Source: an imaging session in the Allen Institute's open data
# The picture on the screen sets how freely VIP cells can burst

VIP interneurons of the visual cortex are best known for reporting an animal's state: they become active when a mouse runs or its pupil widens. The 21 VIP cells recorded here did that, but they also depended on which of eight familiar photographs was being flashed. Three of the pictures left them about as active as a blank screen did. The other five typically held them at less than half that level, and most cells agreed on which three were which. The effect lasted through the grey gaps between flashes and took about three seconds to lift.

There were two other surprises. The cells' rise lagged the start of running by about two seconds. And twice, for two or three minutes, the pupil opened far beyond its usual range while the cells lost their best-known visual signal, the ramp of activity that follows a missing picture.

## The circuit and the experiment

VIP cells, named for the vasoactive intestinal peptide they make, are inhibitory neurons that chiefly inhibit other inhibitory neurons. Their main targets are somatostatin (SST) cells, which restrain the excitatory pyramidal cells and also inhibit VIP cells in return. When VIP cells win this contest, pyramidal cells are released. Other work shows that VIP cells receive acetylcholine from the basal forebrain (reviewed in Fu et al., 2015, eLife), and that they prefer faint stimuli whereas SST cells prefer strong contrast (Millman et al., 2020, eLife). Only VIP cells were visible here, so everything said below about their partners is inference.

The cells lay 175 µm deep in layer 2/3 of primary visual cortex, in a field of about 350 by 400 µm, in a female mouse aged 166 days. Their calcium signals were imaged 31 times a second for 75 minutes. Activity is the background-subtracted rise in fluorescence as a percentage of the resting level (ΔF/F). That level is mostly background, so the percentages understate changes within cells. Differences are given in percentage points.

For an hour, a picture appeared for 250 ms every 750 ms, and the mouse earned water by licking when the picture changed. On 142 occasions a flash was omitted. Five minutes of grey screen came before and after the task, and a short film closed the session. The mouse knew the pictures from 14 earlier sessions but had met omissions in only one.

This mouse was sedentary and impulsive. It ran for 13% of the task. It began a bout of licking about every 3.2 s, much as it did before any picture had appeared, and it spoiled 716 of 901 trials by licking early. Some 41 minutes into the task it all but stopped licking for 15 minutes and let 87 changes pass. Outside this pause it licked to 55 of 71 changes (five more brought free water), but also to 5 of 10 sham changes. The pause offers a comparison of the same cells in a working and an idle animal.

## 1. The cells are mostly quiet, then burst together

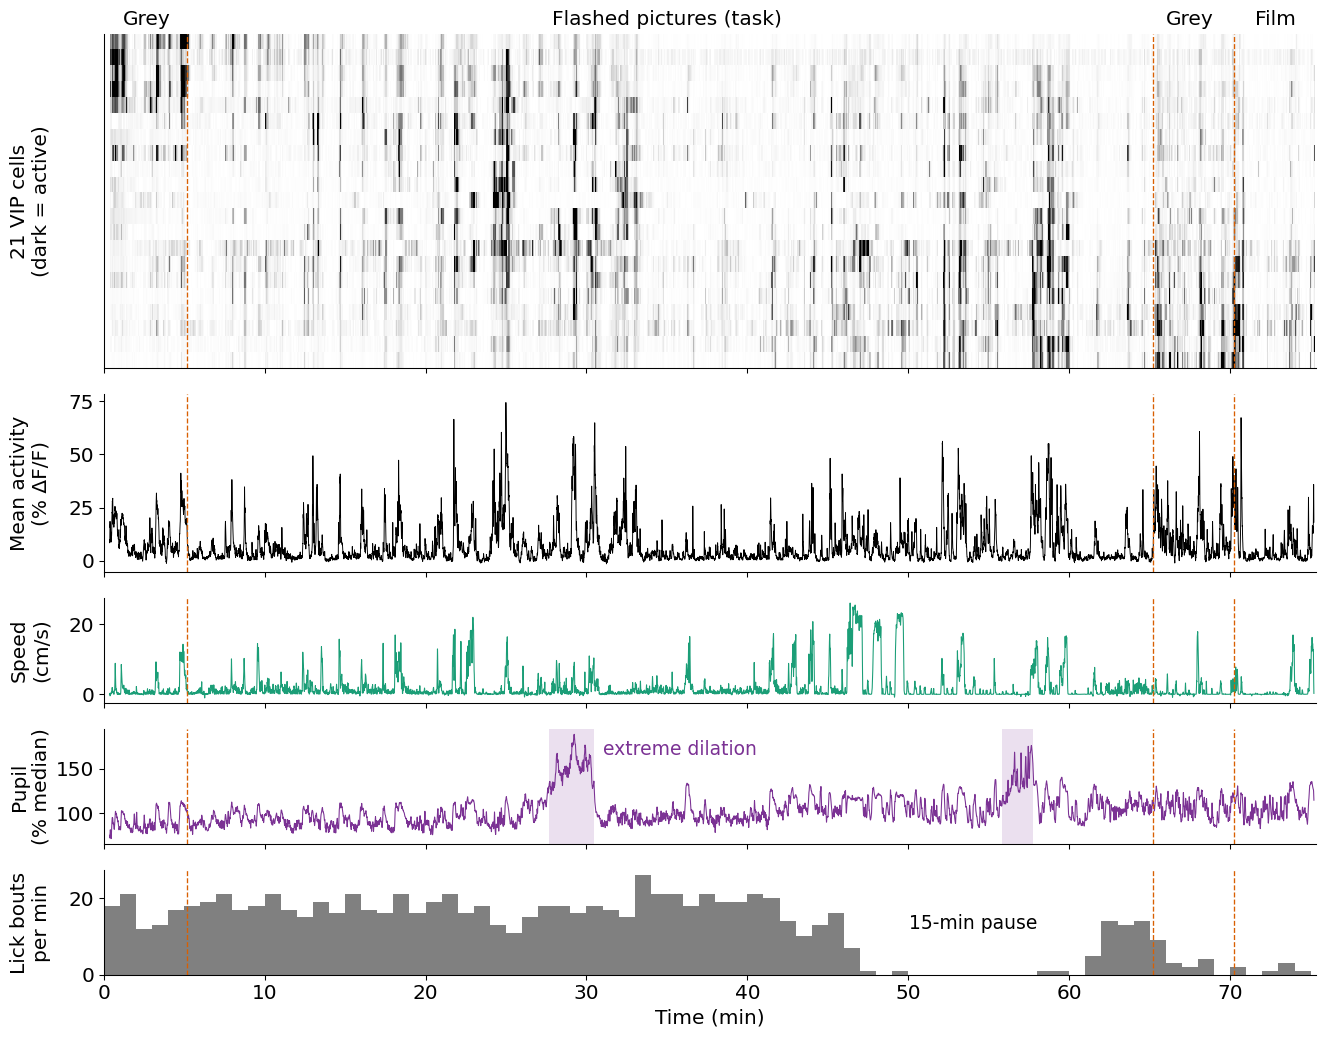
The figure shows the whole session. The dark vertical stripes are moments when many cells are active at once.

During the task the typical cell produced only about six detectable calcium events a minute, with a range of 0.2 to 15 across cells. Events came in clusters: about a third followed the previous one within a second. The population produced 95 bursts, periods when its mean activity exceeded 15%. These lasted a median of 2.1 s and up to 40 s. They filled 14% of the time but held 77% of the summed event activity.

All 210 pairs of cells were positively correlated, with a median of 0.40. Distance hardly mattered: the median was 0.42 for cells within 100 µm and 0.39 for cells more than 250 µm apart. Running accompanied the start of 46% of bursts, against 23% by chance, and 24% began just after an omission, against 5%. But 39 of the 95 came with neither. Running, pupil, licking, the stimuli and brain motion together predicted only 13% of a typical cell's variance in held-out data. The other 20 cells predicted 47%.

A finer pattern lay beneath the common signal. Certain pairs, more often neighbours, were especially close partners, and these partnerships recurred in both halves of the task (r = 0.73). They are tendencies, not established cell types.

A widely shared input is the simplest explanation for the bursts. Some VIP cells can also excite one another through acetylcholine (Granger et al., 2020, eLife), which could turn a modest push into a collective event. Either way, this patch of cortex probably receives its disinhibition in episodes.

## 2. Three pictures permit activity and five suppress it

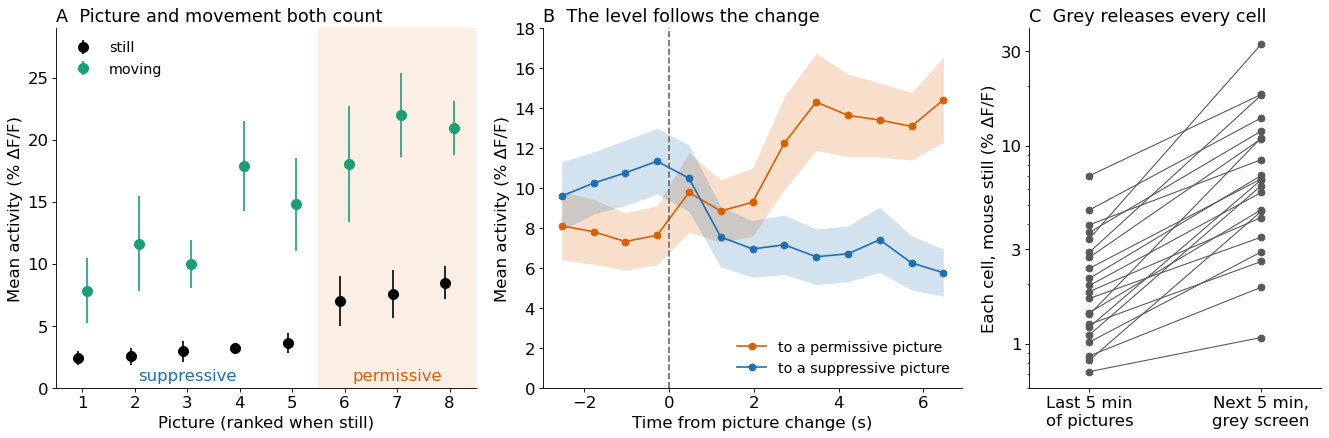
Panel A shows mean activity under each picture, panel B the course of activity across a change, and panel C each cell before and after the pictures ended. Error bars and bands are standard errors.

With the mouse still, and counting each stretch of one picture once, activity averaged 7.6% under three "permissive" pictures and 2.9% under the five "suppressive" ones. Picture identity mattered significantly in 17 of the 21 cells, and 15 had the same top three. When the three were chosen from the licking periods alone and tested in the pause, the levels were 7.1% and 2.4%, and all 21 cells differed in the predicted direction. Over the whole task, bursts filled 20% of the time under permissive pictures and 10% under the others.

Movement raised both levels, to 20% and 13%, and largely preserved the order of the pictures (r = 0.85). Behaviour did not explain that order, which survived allowance for speed, pupil size, eye position and time in the session. Across 163 changes, the levels that the old and new pictures produced at other times predicted the step in VIP activity (rank correlation 0.32). The step in running was unrelated to the pictures.

"Permissive" is a better word than "preferred". At ordinary pupil sizes, no cell was reliably excited by the onset of any repeated picture. A blank screen did as well as the best pictures: when the flashes ended, activity in the still mouse rose from 2.3% to 8.7%, in every cell, with pupil size unchanged. The opening grey period likewise exceeded the first minutes of the task, at 6.9% against 2.9%.

The effect outlasted each flash. Late in the grey gaps, when the screen was identical, event activity remained greater between permissive pictures: about fivefold per stretch in the still mouse, and nearly twofold over the whole task. After a switch to a permissive picture the full level took about 3.5 s to arrive, even in the pause, when the mouse was not drinking. The fall looks quicker in panel B, but changes between two pictures of the same kind also brought a dip of about a point. Allowing for that, rise and fall were both roughly half complete by the second and third flashes.

A plausible mechanism is that some pictures put more contrast on this patch's part of the visual field, recruit more SST inhibition, and so quieten the local VIP cells as a group. That fits the known contrast preferences of the two cell types. The pictures were not available for inspection, however, and local brightness is another candidate: judged by stray screen light, the permissive ones tended to be darker, though not significantly.

Three results limit the claim. The picture sets an average level but says little about when a burst will come: adding it to running and pupil raised the explained variance of population activity only from about 26% to 28%. Suppression could fail: during one 80 s stretch of a suppressive picture, the still mouse's cells averaged 14%. And the response to an omission was about as large after suppressive pictures as after permissive ones, so one missed flash can free the cells whichever picture came before.

## 3. Running recruits the cells slowly, and not in proportion to speed

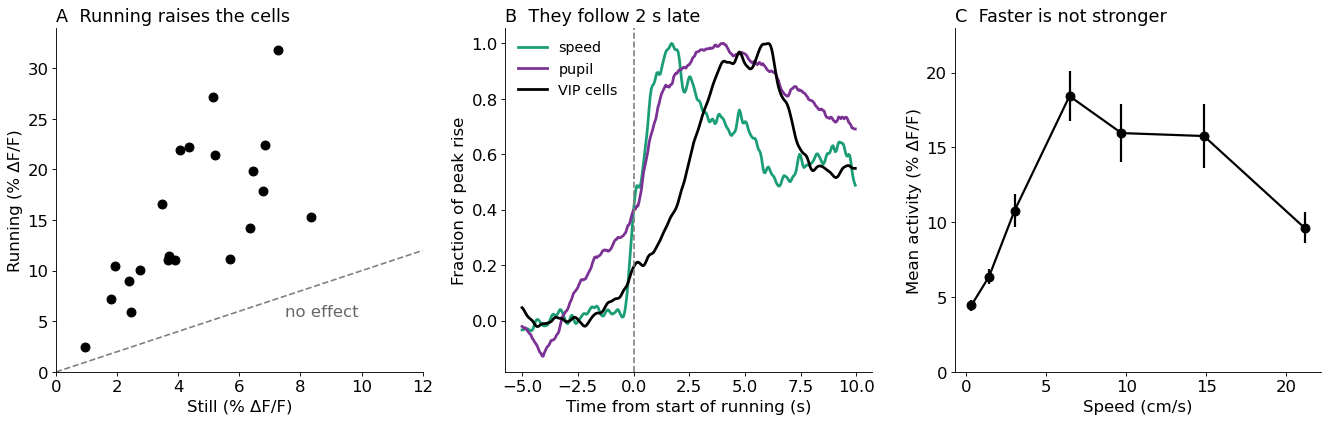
Each dot in panel A is one cell. Mean activity rose from 4.4% at rest to 15.3% during running. Individual cells rose 1.8-fold to 5.5-fold, 20 of them significantly, and none was suppressed.

The timing was less expected (panel B). Over 34 starts from rest, speed and pupil both reached half their rise at about 0.4 s. The VIP population began rising as the mouse set off, but reached halfway 2.0 s after speed did (95% interval 1.4 to 2.9 s). It was most active after four to six seconds, when the mouse was already slowing. Four cells followed within about a second, while the other 17 took two to five. The calcium indicator cannot easily account for this, because the same population rose and peaked within 0.8 s of an omission.

Nor did the cells act as a speedometer (panel C). Activity climbed with speed only up to about 6 cm/s. The drop to 10% above 18 cm/s belongs to three long bouts around the start of the pause, in which the cells were weakly active at every speed. Outside those bouts, activity stayed near 17% in slow and fast running alike. Across 39 running bouts, mean activity ranged from 3% to 47% and was unrelated to speed (rank correlation −0.08).

A direct copy of the motor command would be prompt and consistent. These cells behave more as if running supplied a slowly building modulatory drive, plausibly acetylcholine, which must overcome visual suppression before the group bursts. That interpretation is a guess.

## 4. The omission ramp is shared, unreliable and survives idleness

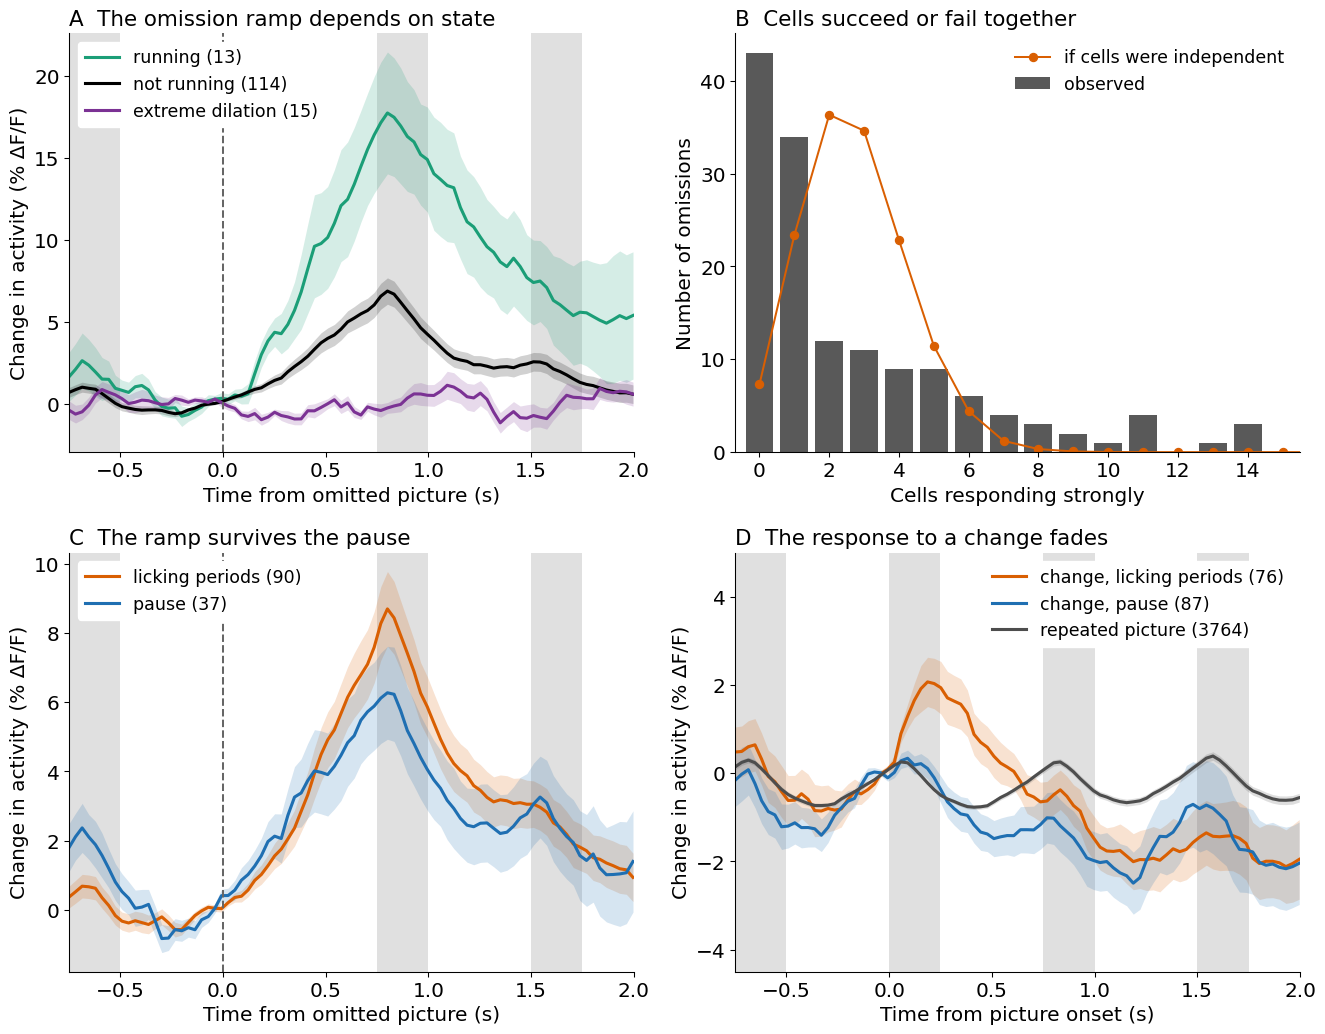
Grey bars mark pictures, and brackets give numbers of trials. Panels A to C concern omissions, and panel D concerns changes.

With familiar pictures, VIP cells are known to ramp up between flashes and to ramp further when one is omitted (Garrett et al., 2020, eLife). These cells did both. Thirteen had a significant ramp in ordinary gaps, and the population swung by about one point per cycle. After an omission, 20 of 21 cells climbed further, by an average of 5.9 points. Activity peaked 0.79 s after the missing onset, just as the next picture cut it off.

The average hides how uneven single omissions were. The largest fifth supplied 66% of the summed response. A typical cell responded strongly, beyond what it did on 97.5% of ordinary flashes, to only 12% of omissions. The cells also succeeded and failed together (panel B). No cell responded strongly on 43 omissions, where independent cells would give about seven such failures. Eight or more cells responded on 14 omissions, where independence predicts fewer than one.

Running enlarged the ramp from 5.7 to 15.0 points, though only 13 omissions fell during running. Work made little difference. Leaving aside the episodes described next, the ramp averaged 7.2 points in the licking periods and 5.5 in the pause, with almost identical medians (panel C).

Release from suppression explains this economically. Each picture pushes the cells down, and a longer gap lets them climb as far as their current drive allows. Their high activity on a steady grey screen, where no flash is due, points the same way. Electrical recordings in this task likewise found that visual cortical firing ramps straight through the time of the missing picture (Nitzan and Buzsáki, 2025, Science Advances). A contribution from learned timing is not excluded, because the rhythm never varied.

## 5. The ramp vanished around two episodes of extreme dilation

Over its ordinary range, a wider pupil went with more VIP activity and slightly larger omission ramps. But twice, for about 170 s and 115 s, the pupil swelled to an average of 151% and 137% of its median diameter. Ordinary running widened it only to 118%. One episode came while the mouse was licking and the other during the pause.

By the usual reading of the pupil, the VIP cells should have been highly active. Instead, when the mouse was still, they averaged 3.6%, against 4.3% during stillness at other times. The 15 omissions in these episodes evoked −0.3 points, compared with 6.7 for the other 127, and none evoked more than about one point (purple in panel A). The ordinary ramp between flashes disappeared too. The loss was only loosely tied to the pupil: 11 omissions in the minute on either side, at ordinary pupil sizes, also gave no ramp on average.

The eye was open and the screen was still flashing. The cells had not become unresponsive or left the focal plane, since running during the episodes drove them to 22% and 30%. What they lost was their suppression by each flash. In the second episode flashes did little, and in the first their effect reversed. They lifted the cells by 0.7 points on average, apart from one spell of movement when a normally suppressive picture lifted them by about 12 points a flash.

The cause is unknown. VIP cells can be excited by novel pictures (Garrett et al., 2020) and by faint stimuli. An unusual state of arousal might have made the circuit treat familiar pictures as new, or something at the eye might have degraded the image and widened the pupil. Two episodes, noticed after the fact, cannot settle this. They do show that a very wide pupil in a still mouse need not mean active VIP cells.

## 6. A changed picture can briefly excite the cells, but reward does not

In the licking periods, a change reversed the usual effect of a flash (panel D of the last figure). Activity rose by 1.9 points, where a repeated picture lowered it by 0.4, and ten cells showed the difference individually. The response peaked at 0.19 s, well before the typical lick at 0.45 s. It was no larger on hits than on misses, so it does not appear to carry the decision. Its median was only 0.6 points: five of the 76 changes, all during running, supplied more than half the total.

In the pause this response was absent, at −0.2 points. Engagement may open a fast excitatory route to VIP cells, perhaps from pyramidal cells that have not adapted to the new picture. But changes were also more frequent in the pause, typically 9 s apart instead of 27 s. At comparable intervals the difference kept its direction but was no longer significant.

Water recruited no cell detectably. One to two seconds after a rewarded change, activity was 1.9 points below its earlier level, not significantly different from the dip after ignored changes. This contrasts with the cortex-wide activation of most VIP cells by reward in mice learning an auditory task (Szadai et al., 2022, eLife). Long training, or suppression by the continuing flashes, might explain the difference.

## 7. A film times the activity, while its size varies with state

Across ten showings of a 30 s film, the population tended to rise at the same moments, with a mean correlation between showings of 0.32, well above chance. Sixteen of the 21 cells had their peak in the final four seconds. As with the pictures, the cells largely agreed about which scenes allowed activity.

The size of the response varied enormously. Mean activity was 21% on the first showing and between 1% and 9% on the others, and it followed both pupil size (rank correlation 0.72) and running (0.66). The first showing was both the freshest and one of the most aroused, so adaptation and arousal cannot be separated. The pattern fits a shared drive that is expressed mainly when the scene relaxes its suppression.

## What this session supports

These are results from one field in one mouse. The focal plane also appears to have drifted: over the task, nine cells lost more than half their resting brightness above background and five more than doubled theirs. The apparent handover from early-active to late-active cells in the first figure should therefore not be read as plasticity. The picture, running and omission effects rest on conditions that alternated many times, which slow drift cannot easily imitate.

Within those limits, the VIP cells here acted largely as one unit. Behavioural state and an unidentified common input pushed them up, and the visual scene held them down by an amount that depended on its content. If they act on SST cells as they do in other experiments, then the disinhibition that nearby pyramidal cells gain from a bout of running builds over seconds, and its level depends on what the mouse is looking at.

